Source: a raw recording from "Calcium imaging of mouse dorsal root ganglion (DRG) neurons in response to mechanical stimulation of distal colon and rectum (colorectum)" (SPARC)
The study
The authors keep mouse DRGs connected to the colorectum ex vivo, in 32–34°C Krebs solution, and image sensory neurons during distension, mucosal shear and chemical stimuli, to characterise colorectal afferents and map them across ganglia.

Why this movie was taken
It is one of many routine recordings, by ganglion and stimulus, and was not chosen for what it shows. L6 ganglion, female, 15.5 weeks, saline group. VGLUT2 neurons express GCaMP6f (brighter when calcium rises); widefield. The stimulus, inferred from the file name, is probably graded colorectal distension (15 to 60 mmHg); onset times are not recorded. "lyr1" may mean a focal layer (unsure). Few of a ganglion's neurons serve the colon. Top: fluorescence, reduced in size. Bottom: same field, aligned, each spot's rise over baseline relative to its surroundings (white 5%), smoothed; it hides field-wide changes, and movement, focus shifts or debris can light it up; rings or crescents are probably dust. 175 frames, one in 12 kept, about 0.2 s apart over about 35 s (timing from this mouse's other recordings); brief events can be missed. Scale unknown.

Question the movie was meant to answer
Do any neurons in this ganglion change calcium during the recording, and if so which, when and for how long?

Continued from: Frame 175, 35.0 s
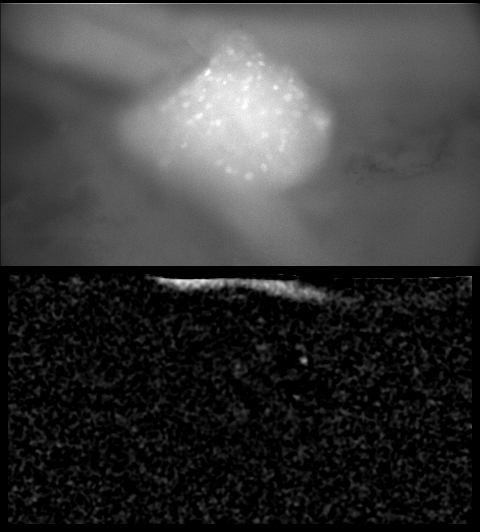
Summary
L6 sensory neurons carry signals from pelvic organs to the spinal cord. Spikes invading their somata open calcium channels and brighten GCaMP6f, then pumps restore resting calcium.

Four times, the whole ganglion was pulled from rest by about 1% of the field width and held for about 5 s, starting at 6.0, 12.4, 18.9 and 25.5 s. These are probably four distension steps, and a growing set of afferents followed them. A shoulder neuron answered all four within about a second. The soma near the tip and one outer shoulder soma joined at the second; a neighbouring outer soma and a mid-flank soma responded mainly at the third and fourth. Eight to ten cells were raised in the last step. Most cleared within one to two seconds of each step; the shoulder neuron stayed slightly raised.

Other neurons kept their own schedules. A flank soma, raised at 0.0 s, dipped by 8 s, peaked at 12% near 12.5 s and faded slowly until about 26 s. An opposite-flank soma rose at 4.8 s and faded by about 10 s. A mid-ganglion soma gave brief transients. Most somata stayed quiet.

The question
Yes, several neurons changed calcium. The shoulder neuron was raised at about 6.3–11.5, 12.6–18.5, 19–25 and 25.6–31.5 s, the tip soma at about 12.7–17, 19–25 and 25.8–33 s, and the outer shoulder mainly at 26–31 s. The 7.8, 16.9, 23.3 and 30.0 s frames show recruitment growing step by step. Movement alone does not explain it: signals kept rising or falling while the ganglion was still, differed between steps at the same position, and spared most somata.

Two other distension recordings of this ganglion show the same timing, with the same shoulder and tip cells following it; in a shear recording they do not. The pressures are inferred from order and from the published 15, 30, 45 and 60 mmHg steps of 5 s (PMC6513768), because no pressure trace came with the file. The opposite-flank, mid-ganglion and late 35.0 s signals are small and less secure.

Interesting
1. Thresholds seem to differ between neighbouring cells: the shoulder neuron fires from the first step, while two touching outer somata join at different later steps. Low- and high-threshold muscular afferents would do this. Confidence is good for the order, low for absolute pressures. Record pressure with imaging and repeat with a slow ramp.

2. The shoulder neuron keeps 1 to 3% of its rise between later steps, though it returned fully after the first. Afterdischarge or slow calcium clearance could explain it. Confidence is moderate for the effect, low for its cause. Record spikes from this soma, or silence the nerve with lidocaine just as a step ends.

3. The flank soma's slow rise and fall, and the mid-ganglion soma's brief transients, ignore the steps. They may be ongoing activity in neurons serving other targets, or injury discharge from dissection. Confidence is good that they are not step-locked, low on origin. Trace colonic neurons with fast blue, image before any stimulus, then cut the peripheral nerve.

